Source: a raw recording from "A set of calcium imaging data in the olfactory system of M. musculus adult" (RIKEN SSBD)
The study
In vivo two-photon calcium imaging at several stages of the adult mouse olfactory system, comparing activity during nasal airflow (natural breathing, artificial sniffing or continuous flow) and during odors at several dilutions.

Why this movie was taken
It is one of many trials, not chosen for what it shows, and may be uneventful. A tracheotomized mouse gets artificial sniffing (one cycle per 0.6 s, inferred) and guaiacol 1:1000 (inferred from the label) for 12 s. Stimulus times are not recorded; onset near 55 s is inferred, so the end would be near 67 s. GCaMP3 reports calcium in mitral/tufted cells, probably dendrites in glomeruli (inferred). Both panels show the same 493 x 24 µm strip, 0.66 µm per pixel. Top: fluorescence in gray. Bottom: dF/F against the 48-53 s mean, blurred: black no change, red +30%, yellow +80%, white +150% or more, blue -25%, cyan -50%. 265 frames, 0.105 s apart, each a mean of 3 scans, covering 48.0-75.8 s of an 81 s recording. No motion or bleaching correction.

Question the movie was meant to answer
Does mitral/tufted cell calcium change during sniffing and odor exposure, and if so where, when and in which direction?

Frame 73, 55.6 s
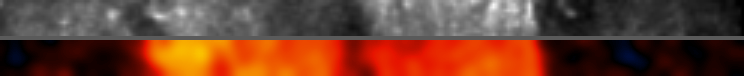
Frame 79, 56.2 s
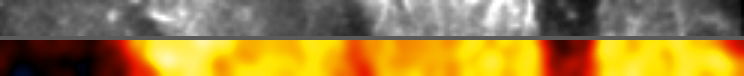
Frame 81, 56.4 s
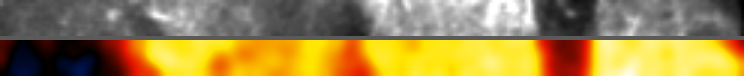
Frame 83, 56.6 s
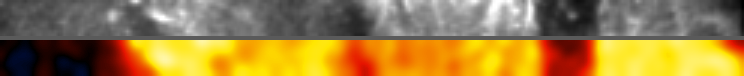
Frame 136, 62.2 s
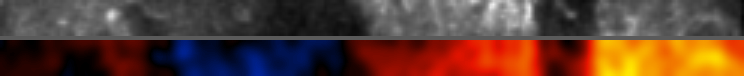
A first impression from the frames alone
Guaiacol moves the neighbors from a small lead to about half a sniff out of step before their response collapses. Seen: at 56.2 and 56.6 s the neighbors are high while most of the bright glomerulus is in its trough, and at 56.4 s the relation reverses. In plain air the two rise almost together. Inference: if odor is strongest in part of each sniff and blocks or inhibits this input there, calcium would peak only when odor falls, so the inversion could be the first sign of the later silence. A different arrival time of odor and air drive is the main alternative.

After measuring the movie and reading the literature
Strong odor flips sniff timing in one area
In clean air two adjoining areas of the mouse smell center brighten almost together with each artificial sniff, but from the second sniff of a strong odor one brightens when the other dims, while its signal sinks below its starting level; this happened in all four recordings of one site in one mouse.

What could not be tested comes first. No weaker odor, other field, sensory-neuron recording or drug condition was available, so the cause is untested, and everything below concerns one domain at one site.

Each artificial sniff of plain air makes the bright glomerulus and the domain to its left brighten almost together, the left one ahead by about a tenth of a cycle. The first reader proposed that guaiacol moves the left domain about half a sniff out of step before its response collapses. The timing change is real. The two were in phase in 46 of 46 plain-air sniffs, antiphase in 28 of 28 sniffs from the second to the eighth of odor, and antiphase in 43 of 44 later ones, in 4 of 4 trials. The shift is present at the second odor sniff rather than building up. The bright glomerulus keeps its clock, so the left domain moved. The right neighbor does not invert, so "neighbors" is too wide.

Processing could not have made it. Averaging three scans, simulated on an in-phase rhythm, never inverts it. Display gamma makes no difference, nor does removing slow trends, and the key regions are not clipped. The excerpt covers the whole odor period; baseline choice rescales a rhythm but cannot invert it (inference). A far-left region is always antiphase and correlates with the left domain in odor, which could suggest leakage. But after odor it keeps pulsing while the left domain is nearly flat. Motion along the optical axis was not measured.

What it means is less certain. The left domain responds to the first odor sniff with or before the bright glomerulus, so late odor arrival is unlikely. Inhalation first excites the domain and from the next sniff appears to suppress it. Overdriven sensory input fits best, since silencing is known in mutant sensory neurons and mitral/tufted suppression usually tracks reduced input. Inhibition locked to inhalation is close behind.

Several results count against a simple "flip, then silence". The inverted rhythm shrinks but lasts through odor, and only after odor is the domain nearly flat. The first trial flipped as fully but declined more slowly. The returning lead is slightly larger than before odor. The flip precedes the fall below baseline, but whether it predicts or causes it is unknown.

The nearest paper opened shows inhalation-locked suppression under odor in single cells. The likely source paper is about odor-dependent timing and could not be read. I score this a solid new case of a known kind.

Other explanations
1. Inhibition locked to inhalation, from strongly driven glomeruli or local interneurons (about 30%, inferred). For: N dips when B peaks; the inverted rhythm persists through odor and nearly vanishes once odor ends; tufted-cell hyperpolarization after inhalation is published (PMC7378796). Against: N's air rhythm stays lost after odor although R has largely declined; B still pulses, so not decisive.

2. Odor drives this domain at its own late phase, replacing the air phase (ordinary odor phase coding, about 18%). For: stable late peaks from sniff 2; a weak late shoulder in the first odor sniff in 3 of 4 trials. Against: the first odor sniff rises as early as B. A long response with a late component cannot be excluded at 0.105 s.

3. Later physical arrival of odor (about 3%). Against: N crosses threshold with or before B and before R in 4 of 4 trials.

4. Slow trend, sensor saturation, display or frame averaging (about 1%). Against: see full report; a monotonic sensor can flatten but not invert (inference).

5. Motion, blood flow or leakage from antiphase L (about 3%). Favoring it: r(N2,L) is 0.81-0.92 in early odor, and in late odor N's oscillation is smaller than L's. Against: early in odor N oscillates more than L in absolute terms, and after odor L keeps 19-24 x10^-3 F while N falls to 0.4-2.0 x10^-3; in-plane sniff-locked shift is at most 0.2 px of the enlarged image. Axial motion was not measured.

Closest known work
Nearest paper opened: PMC3432043 (passages). Rat mitral/tufted cells, intracellular: odor can evoke a negative respiration-related membrane oscillation and suppressive synchronized firing around the inspiration/expiration transition; other cells go positive. Same: inhalation-locked suppression under odor. Left as new, against the passages read: a whole glomerular domain that goes from in phase to antiphase by the second odor sniff, while calcium is still far above baseline, and then sinks below baseline.

PMC7378796 (passages): mitral cells use a wide range of temporal shifts to encode odor; tufted cells hyperpolarize after inhalation. No half-cycle flip of a domain in the passages read.

PMC8059884 (passages): glutamate input to mitral/tufted cells can be adapting, suppressive or biphasic, more adapting at higher concentration. Phase inversion not in passages read.

PMC7198493 (passages): sensory neurons lacking OMP are silenced by repeated stimulation. Candidate mechanism only; mutant tissue, no sniff phase.

PMC6597857 (passages): inhalation-linked suppression exists but is rare at slow artificial inhalation.

PMC8578712 (passages): mitral/tufted suppression is largely not due to presynaptic inhibition of sensory input.

Iwata et al. 2017: not opened; may already contain this.

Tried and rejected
Slow trend (surrogates, polynomial orders 1-4): rejected. Frame averaging of 3 scans: 200 simulated recordings of an in-phase rhythm on an odor transient returned lags of -0.118 to -0.081, never an inversion. Display gamma: uncorrected gray gives the same +0.45 to +0.49. Gradual rotation: rejected for onset at one-sniff resolution. B shifting instead of N: rejected. Leakage or motion shared with L: judged unlikely; axial motion untested. Deconvolution (0.15-0.6 s): lags unchanged, as any shared filter must give, so it does not test region-specific kinetics. Double peak in the first odor sniff: only a shoulder, not claimed. Lower-concentration trial: not available. Corrections to my first draft: the domain does not go silent during odor, and its post-odor lead (-0.13 to -0.17) is slightly larger than before odor (-0.06 to -0.11), not the original one.

